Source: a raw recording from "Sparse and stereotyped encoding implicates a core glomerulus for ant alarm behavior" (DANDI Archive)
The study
The authors image odour-evoked calcium responses across the antennal lobe, the brain's first smell centre, in living clonal raider ants (Ooceraea biroi). They ask how alarm pheromones are represented across glomeruli and how alike this is between individuals. The collection covers alarm pheromones, general odorants and a paraffin oil control.

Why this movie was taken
It is one trial of many, not selected for its content, from the unilateral alarm pheromone set (ant1-m4-d21-y2022; worker, 92-99 days into adulthood). The alarm pheromone 4-methyl-3-heptanol (12%) was given from 2.3 to 7.3 s. GCaMP6s in olfactory sensory neuron axons brightens as calcium rises. Right antennal lobe; up is lateral, right anterior, though the picture may be rotated or mirrored. Left panel: fluorescence, dim planes brightened. Right panel: largest dF/F among planes against the first two volumes, black 0% or less to white +150%; falls are not shown, and movement or depth drift can cause speckle, patches or bright edges. Maximum projection of 8 of 33 planes (35-140 µm deep, 15 µm apart), so depth is lost and intervening planes are missing. Sideways shifts corrected per plane; bleaching not corrected. 40 volumes, about 1.2 s apart, 0-47.18 s; 0.385 µm per pixel.

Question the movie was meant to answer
Does fluorescence in the antennal lobe change in relation to the odour, and if so where, when and for how long?

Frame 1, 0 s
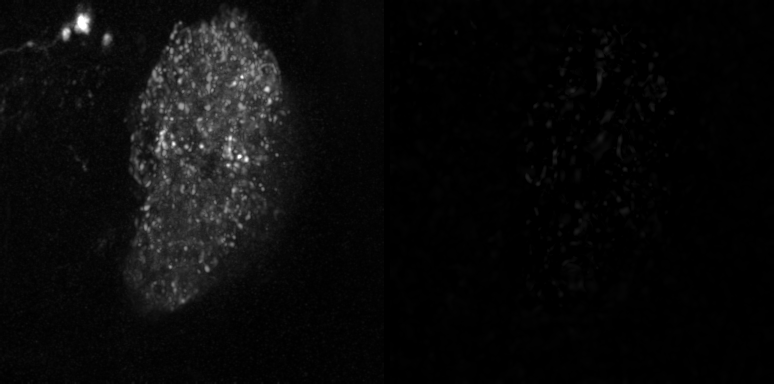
The antennal lobe is the ant brain's first smell centre, where axons of olfactory sensory neurons arrive from the antenna. From other work, neurons carrying the same odorant receptor generally converge on one glomerulus, and clonal raider ants have roughly 500 glomeruli. There the axons release transmitter onto projection neurons, which carry the signal to higher brain centres, and onto local interneurons. When an odorant opens receptor channels, spikes reach the axon terminals and calcium enters through voltage-gated channels. GCaMP6s reports that entry, so it shows the sensory input to the lobe rather than its output. From 2.3 s, the alarm pheromone 4-methyl-3-heptanol will test which glomeruli are driven, whether few or many, and how long they stay active.

The lobe is now at rest, before odour. Its axons form a dense, elongated mass with a granular texture, showing GCaMP6s filling fibres and terminals at resting calcium. Individual glomeruli are hard to separate because depths are overlaid. Only faint, scattered specks appear in dF/F, as expected since this volume is part of the baseline; no glomerulus-sized region stands out. A few bright bodies with a thin process outside the lobe are probably labelled cells, whose identity this frame cannot settle.

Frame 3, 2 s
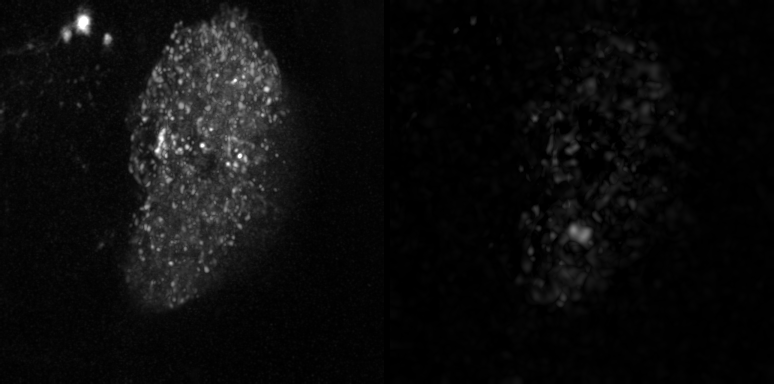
One small group of sensory axon terminals loads with calcium just as the odour command begins, probably too early to credit to the alarm pheromone. In the lobe's medial third, if the stated orientation holds, GCaMP6s brightens over a compact, smooth patch about 7 µm across that was absent one volume earlier, and raw fluorescence rises there too. The volume starts at about 2.4 s, only a tenth of a second after the command at 2.3 s, and odour must still travel to the antenna. Spontaneous spikes opening calcium channels are therefore at least as likely as a receptor-driven response. The patch has two touching lobes, so it could be one glomerulus or two neighbours at different depths.

Elsewhere the lobe shows only weak, broken speckle. The tissue probably moved slightly in depth: the thin process beside the bright cell bodies fades at the same time, and this is the first volume outside the baseline. Movement explains the speckle better than the patch; a signal that grows as odour builds up would favour a response to it.

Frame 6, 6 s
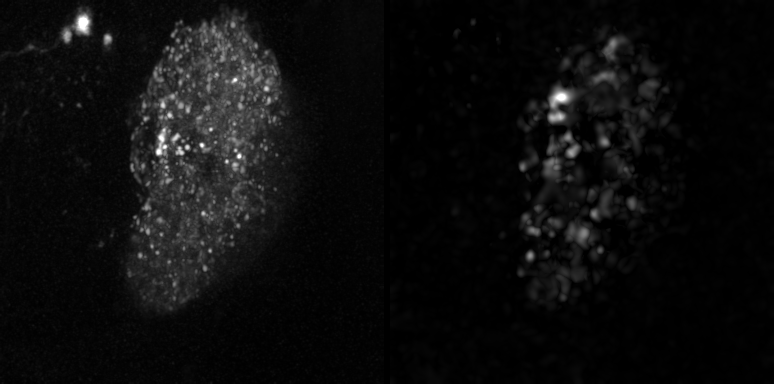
The alarm pheromone now seems to be strongly driving a small set of sensory axons. Between about 4.8 and 6 s, while the odour command is on, GCaMP6s rises abruptly in a compact spot about 7 µm across at the posterior edge of the lateral half of the lobe, if the stated orientation holds. Its core reaches the top of the dF/F scale, a smaller spot just medial to it rises too, and raw fluorescence brightens there by roughly half. Calcium is probably entering the terminals of one or two glomeruli. The steep rise comes about 2.5 to 3.7 s after the command began, which may reflect odour travel and slow GCaMP6s accumulation.

Weaker patches appear at the lateral tip and elsewhere, but movement could contribute, since posterior speckle had been building since 4 s. The earlier medial patch is still visible, which argues against a one-volume artefact, but it begins to dim just as this surge starts. Ongoing activity therefore fits it better than a response to the odour, though drift could contribute.

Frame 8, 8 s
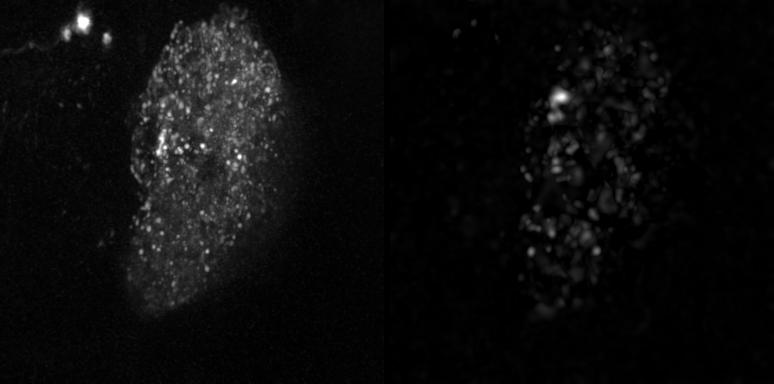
The sensory axons in the posterior-edge spot keep their calcium high to the end of the odour and just past it. GCaMP6s there is as strong or slightly broader at about 7.3 s, the last volume of the command, and dims only modestly by 8.5 s, as does the smaller spot medial to it. The spot holds its place and shape while the surrounding speckle rearranges, which strengthens the case for a real response in one or two glomeruli. Terminals may still be firing on lingering odour, or calcium may be clearing while slow GCaMP6s lags behind; one volume after offset cannot separate these. A faint new signal also appears at 8.5 s midway along the anterior half of the lobe, too weak so far to interpret.

The weaker patches at the lateral tip and just medial to it persist at 7.3 s, then almost vanish by 8.5 s. That could be a brief response ending, but dF/F texture changes across the whole lobe at the same moment, so a depth shift is at least as likely. The earlier medial patch has faded to about half its strength, much of that while the odour was still on, so its link to the odour is weak.

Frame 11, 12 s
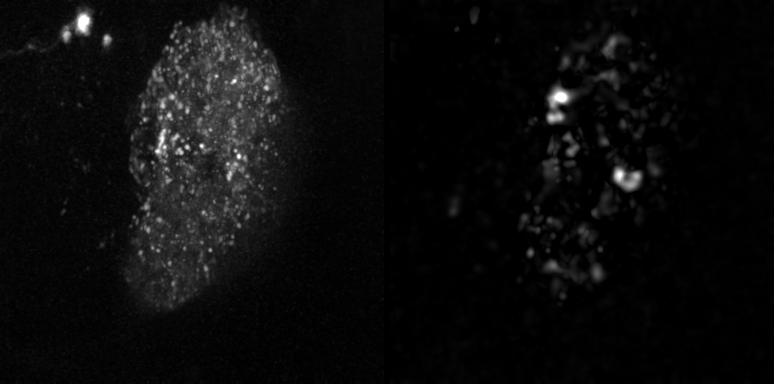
A second set of sensory axons is now loading with calcium, around and after the end of the odour command. Midway along the lobe in its anterior half, if the stated orientation holds, a faint arm at 8.5 s becomes a crescent at about 9.7 s and brightens in each volume to 12.1 s, with raw fluorescence rising there too. The crescent is about 8 to 10 µm across, and its hollow centre suggests one glomerulus with terminals in its outer rim, as sensory axons are arranged in some other insects. Its first trace comes about 1 s after the command ended, and odour reaches and leaves the antenna later than the command, so it could be a delayed response, an off response, lingering odour or spontaneous firing; one trial cannot separate these.

The posterior-edge pair stays active about 5 s past the odour. It dims at 10.9 s and recovers at 12.1 s, just as the lateral-tip patches vanish and return. That shared flicker points to depth movement, so the patches' loss at 8.5 s was probably not a response ending. The crescent's steady growth through the flicker makes movement an unlikely cause.

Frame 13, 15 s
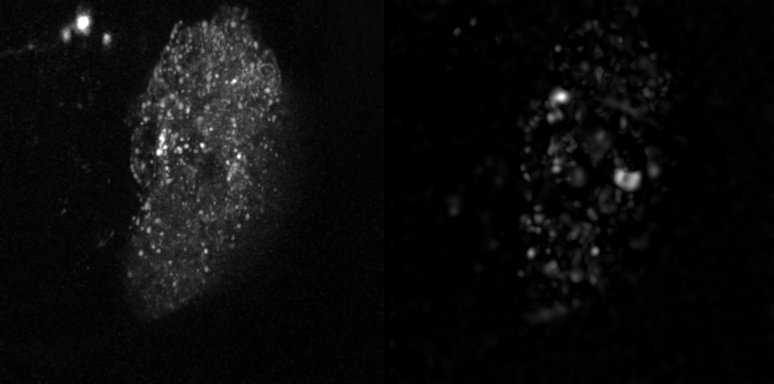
The two sets of sensory axons both stay loaded with calcium, but the late crescent has stopped climbing. GCaMP6s in the crescent is highest at about 13.3 s and dims slightly by 14.5 s, suggesting that calcium entry and clearance have come close to balance. The main posterior-edge spot loses much of its width and its smaller partner fades further, but the spot's mean dF/F, about 100%, is no lower than in the earlier shared dips at 8.5 and 10.9 s, so a fall in calcium is not shown. The spot's core is still clear about 7 s after the odour command ended. GCaMP6s decay alone probably would not last that long, so residual odour or continued firing may be sustaining it.

The lateral-tip patches vanish again at 13.3 s, so depth movement probably explains most of the pair's dimming, and the faint new central patches are not secure responses. The crescent's hollow partly fills, weakening my outer-rim interpretation.

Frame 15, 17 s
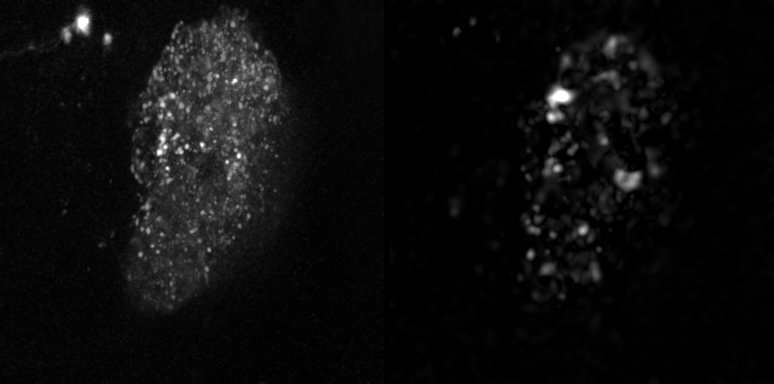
The posterior-edge sensory axons still hold high calcium nearly 10 s after the odour command ended. GCaMP6s in both the main spot and its smaller medial partner brightens again at about 15.7 s and further at 16.9 s, when the main core fills the top of the dF/F scale. The lateral-tip patches return with the pair, so depth movement probably caused much of the preceding dip. It may also exaggerate this recovery, so renewed firing cannot be claimed. Lingering odour or sustained firing could maintain the signal.

The late crescent is dimmer than at its 13 s peak while keeping its shape, so calcium clearance there may now exceed entry, although drift could contribute. A small point about 4 µm across flares at 15.7 s where the early medial patch had been: raw fluorescence rises by about three quarters in one volume and is only slightly lower at 16.9 s. That fast rise in a compact place looks like a calcium transient in a few terminals. It begins over 8 s after the odour command ended, so it is probably spontaneous rather than a response, though movement could add to it.

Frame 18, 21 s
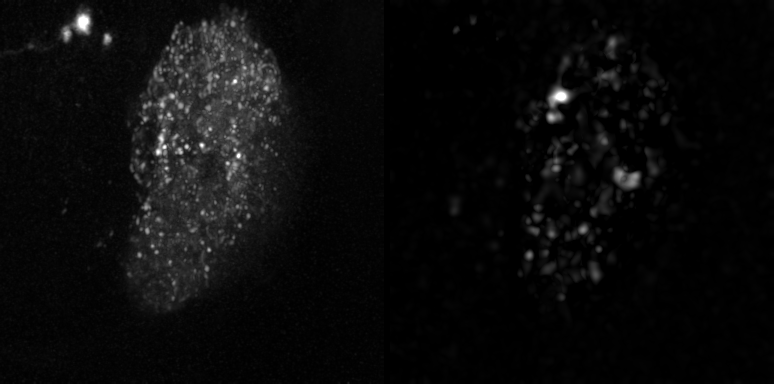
The two sets of sensory axons stay loaded with calcium about 13 s after the odour command ended, which points to slow clearance backed by continued entry, probably from lingering odour or sustained firing. GCaMP6s in the posterior-edge pair stays near its recovered level through about 18 and 19 s, then the main spot narrows and its smaller partner dims at 20.6 s, though the main core still reaches the top of the dF/F scale. The lateral-tip patches and much of the speckle weaken in the same volume, as in the earlier dips, so this cannot yet be read as the start of decay.

The late crescent has dropped to roughly 50 to 60% of its 13 s peak dF/F and now fluctuates around that lower level, weaker at 18 and 19 s and clear again at 20.6 s. Part of its calcium has probably cleared, while the rest persists. Its rise as the pair weakens is better explained by depth movement affecting separate planes differently than by one glomerulus suppressing another. The small point in the medial half fades unevenly but is still raised at 20.6 s, so those terminals remain loaded for at least 5 s.

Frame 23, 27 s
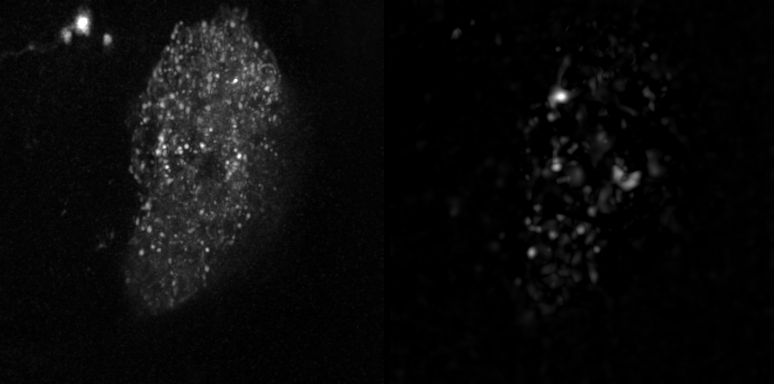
The posterior-edge sensory axons are probably beginning to clear calcium slowly, some 14 to 19 s after the odour command ended. GCaMP6s in the main spot dips, recovers at about 23 s, then stays lower at 24.2 and 25.4 s and regains only part of its strength by 26.6 s; its smaller medial partner shrinks to a faint remnant. The earlier dips rose and fell with the lateral-tip patches, but at 25.4 s those patches return while the spot stays dim, so depth movement alone explains this fall less well. Calcium entry is probably weakening as residual odour or firing fades, though drift could still contribute.

The late crescent holds its place and dims only slightly, so its terminals remain loaded about 17 s after it appeared. Its notch is clearer again, leaving open whether the terminals sit in an outer rim. Weak patches beside it persist but do not grow, and drift could produce them.

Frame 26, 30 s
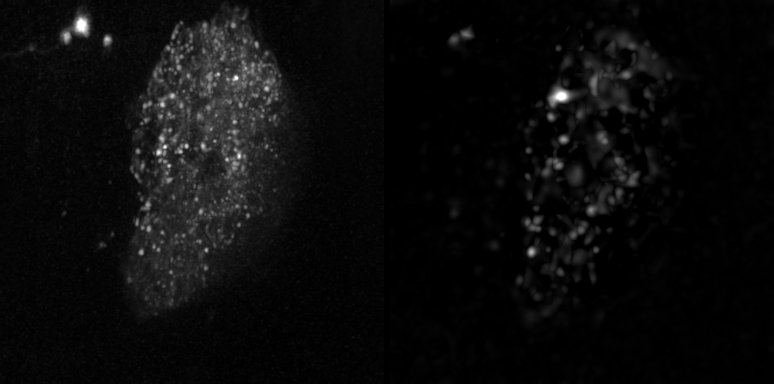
The late crescent's sensory axons lose about half of their remaining GCaMP6s signal over about 3.6 s, some 20 s after the crescent first appeared, adding to the decline since its peak at 13 s. Its lateral arm fades first, by 27.8 s, and the rest dims and breaks into a small remnant by 30.2 s. This could be calcium clearing as firing stops, but the tissue is probably moving as well: broad, weak patches with curved edges spread through the lateral end of the lobe at 29.0 and 30.2 s, while dF/F rises along the edge of a bright cell body outside it. A late recruitment of many lateral glomeruli is therefore unlikely, and the crescent's fall may be partly a depth shift.

The posterior-edge axons instead stay loaded about 23 s after the odour command ended. The main core again comes close to the top of the scale and its medial partner partly recovers, although raw fluorescence in the spot stays below its level at 18 s. Residual odour or continued firing could sustain this signal while calcium clears slowly, though drift may exaggerate the rise.

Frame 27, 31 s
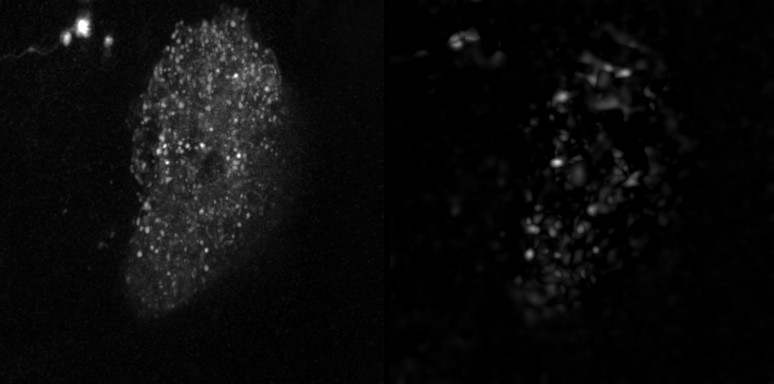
The posterior-edge sensory axons lose much of their GCaMP6s signal in one volume, about 24 s after the odour command ended, but the cause is probably mixed. The main spot drops from the top of the dF/F scale to a modest core, and its medial partner fades. GCaMP6s could dim this quickly if firing stopped. However, the tissue clearly moves at the same moment: the thin process beside the cell bodies reappears, dF/F strengthens around those cells, and the broad lateral patches become streaks and angular fragments. A depth shift therefore probably accounts for much of the drop, and true calcium clearance needs a fall that lasts.

The late crescent shows no clear recovery. A small point near the posterior edge, midway along the lobe, flares now; it is smaller than a usual glomerular patch and coincides with the shift, so it is not a secure new response. A faint oval central patch barely changes, suggesting that depths are affected unequally.

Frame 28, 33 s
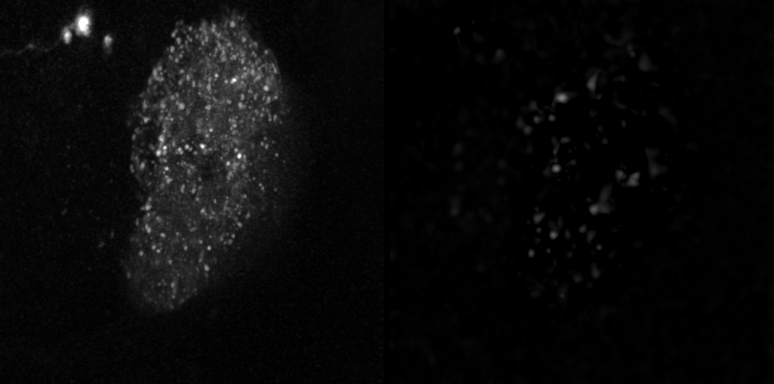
The posterior-edge sensory axons still carry some of their calcium signal about 25 s after the odour command ended, but they do not regain it as the tissue moves again. GCaMP6s in the main spot keeps its place as a modest, slightly weaker core. Meanwhile the lateral streaks and central oval patch all but vanish, and dF/F around the outside cell bodies fades, so those were probably products of movement. The spot's failure to rebound as these signs ease makes real calcium clearance somewhat more likely, perhaps as firing or residual odour wanes. Still, earlier dips also came with loss of the lateral signal, so the depth may not have returned to its starting position.

The small point midway along the posterior edge weakens and sits slightly displaced, consistent with drift rather than a new response. A faint notched patch in the anterior half, probably the late crescent's remnant, persists without clear recovery.

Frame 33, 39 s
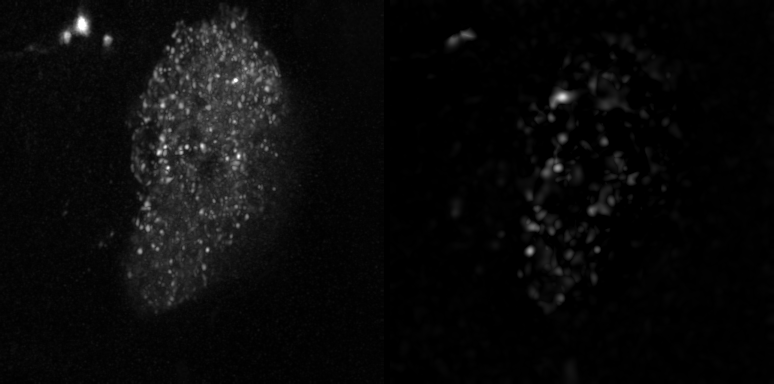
The posterior-edge sensory axons probably still hold raised calcium about 31 s after the odour command ended, at a lower level than at 30 s. GCaMP6s in the main spot nearly vanishes at 33.9 and 35.1 s, then returns in one volume at 36.3 s, in the same place, its core within the upper part of the dF/F scale. It dips and is bright again at 38.7 s. The central oval patch and lobe-wide speckle return with it, so the terminals probably went out of the imaged depth and came back. A fresh burst of firing could brighten them this fast, but would not explain the shared change. Each return is weaker than the last strong one, about 95% and then 82% mean dF/F against 123% at 30.2 s, so calcium is probably clearing slowly beneath the flicker, with bleaching and drift adding to the fall. The smaller medial partner remains faint.

A spot on the anterior flank of the medial third flares at 35.1 s, as the tissue moves, just as the same place had briefly brightened at 25.4 s, and is not a secure response. The late crescent's probable remnant persists weakly, without regaining its former strength.

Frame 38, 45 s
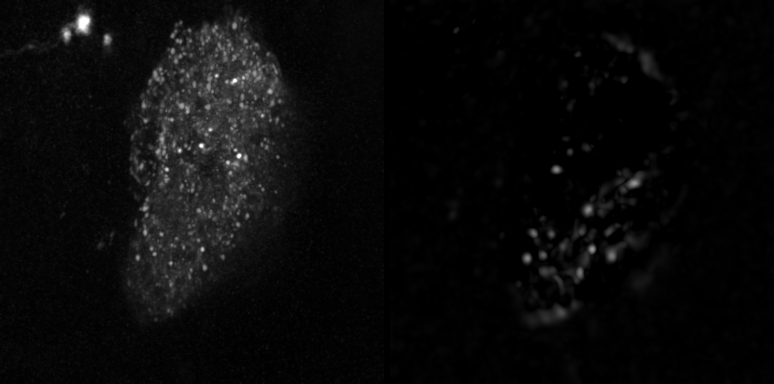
The posterior-edge sensory axons probably keep raised calcium until at least about 41 s, some 34 s after the odour command ended, but their state is then hidden by tissue movement. GCaMP6s in the main spot stays strong through 41.1 s, dims abruptly at 42.3 s, partly recovers at 43.6 s and is lost at 44.8 s. In that last volume dF/F disappears across almost the whole lateral half, leaving bands along its anterior margin and the medial tip, while the process beside the outside cell bodies is clear. Hundreds of glomeruli would not plausibly lose calcium together within 1.2 s, so the lobe has probably shifted or tilted in depth. The spot's loss cannot be read as the response ending.

The anterior arm of the late crescent brightens again, from near its resting level at 38.7 s to a compact spot by 41.1 s, with raw fluorescence rising about 50%, and then fades gradually to 44.8 s. A rapid rise and slow fall at a site that was active before suggest renewed calcium entry in the same terminals or a close neighbour. It starts over 30 s after the odour, so spontaneous firing is more likely than a response, and drift may contribute. The central oval patch brightens, then fades, probably with movement.

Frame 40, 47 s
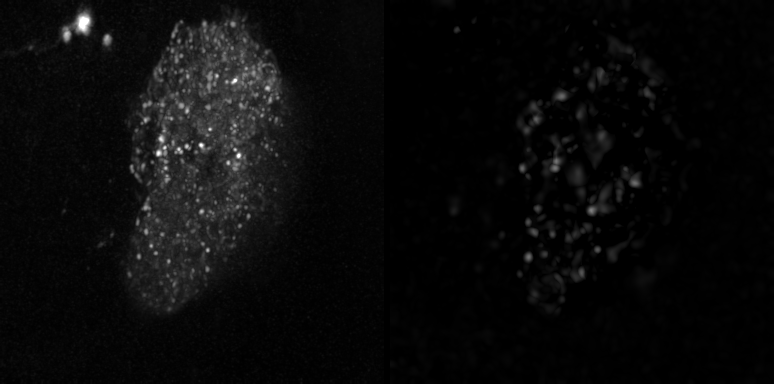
The posterior-edge axons probably still hold some calcium nearly 39 s after the odour command ended. At 46 s, while the rest of the lateral half is still mostly dark, a compact, angular spot returns in exactly the place of the main response, its core at about 60% dF/F, and it remains as a fainter core at 47.2 s. Its disappearance at 44.8 s was therefore probably a loss from the imaged depth rather than the end of the response, although the signal is now well below its earlier strength. At 47.2 s scattered dF/F returns across the lateral lobe, the central oval patches reappear and the process beside the outside cell bodies fades, so the tissue has probably moved partly back. The crescent's anterior arm stays raised but dims.

Overall, the best-supported odour response is sparse: sensory axons of perhaps one or two glomeruli load with calcium from 4.8 to 6 s, flicker with movement, and decline slowly without clearly ending. The crescent, at about 8.5 to 30 s, is a plausible delayed response. Depth drift prevents exact durations, and this trial alone cannot exclude spontaneous activity.

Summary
Olfactory sensory neurons send axons from the antenna into the antennal lobe, where those sharing a receptor generally converge on one glomerulus. Odour-evoked spikes open calcium channels in the terminals, and GCaMP6s reports that entry. Before odour, the lobe showed only resting fluorescence and faint speckle. At 2.4 s a weak medial patch appeared, then faded during the odour; a point at the same site flared at 15.7 s, so activity there was probably spontaneous. Between 4.8 and 6 s, during the alarm pheromone, axons at the posterior edge of the lateral half loaded strongly with calcium, with a smaller partner just medial, probably in one or two glomeruli. The main spot flickered with movement, weakened slowly, and was still in place at 46 to 47 s. A second, crescent-shaped group in the anterior half began at about 8.5 s, just after odour offset, peaked at 13 s, held a lower plateau and shrank to a remnant by 30 s; its anterior arm flared again at 41 s. Depth movement caused shared flickers throughout and darkened the lateral lobe at 44.8 s.

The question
Largely yes. Fluorescence rises in relation to the odour in a sparse pattern, as in other clonal raider ants given this pheromone (PMC11265976). The posterior-edge spot appears by 6 s, during the odour, and is bright at 12 and 21 s. It dims to a modest core at 33 s, returns strongly at 36 s, and is weak at 46 to 47 s. It therefore probably lasted at least 38 s past offset while declining. The crescent, clear at 12 and 21 s and a remnant by 33 s, is a probable delayed response lasting about 8.5 to 30 s. In a second trial of the same odour in this ant, both sites brighten again, posterior edge first, and the crescent has the same notched shape; the medial patch does not recur. With 6-methyl-5-hepten-2-one the posterior-edge spot responds but the crescent does not. Depth drift prevents exact durations, no paraffin oil trial was compared, and weak responses elsewhere cannot be separated from movement.

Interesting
1. The posterior-edge axons stay loaded far longer than the 5 s odour and probably longer than GCaMP6s decay alone allows. In most fly glomeruli, positive sensory-axon responses fall quickly after offset and reach baseline within a 20 s recording (PMC5960692). Lingering odour or sustained firing could prolong this one. I am moderately confident that the signal is prolonged, but not of the cause. Measuring odour at the antenna with a photoionisation detector, while recording antennal spikes, would separate them.

2. The crescent is first visible about 1 s after offset, some 2 to 4 s after the posterior-edge rise. Sensory neurons might differ in timing, through slow receptor activation, offset firing or release from inhibition; fly sensory axons include both prolonged and off responses (PMC5960692). Confidence that it follows the odour is moderate, because it recurred in the second trial; its trigger is unknown. Varied odour durations and paraffin oil would show whether its onset follows offset or onset.

3. The crescent's notched, partly hollow shape could mean that sensory terminals occupy only part of a glomerulus, or that two neighbours overlap in depth. Its return in the second trial suggests anatomy rather than noise. Confidence is low to moderate, because the hollow partly filled at 13 to 14.5 s. Finely spaced planes, followed by synaptic staining of the same lobe, would test this.

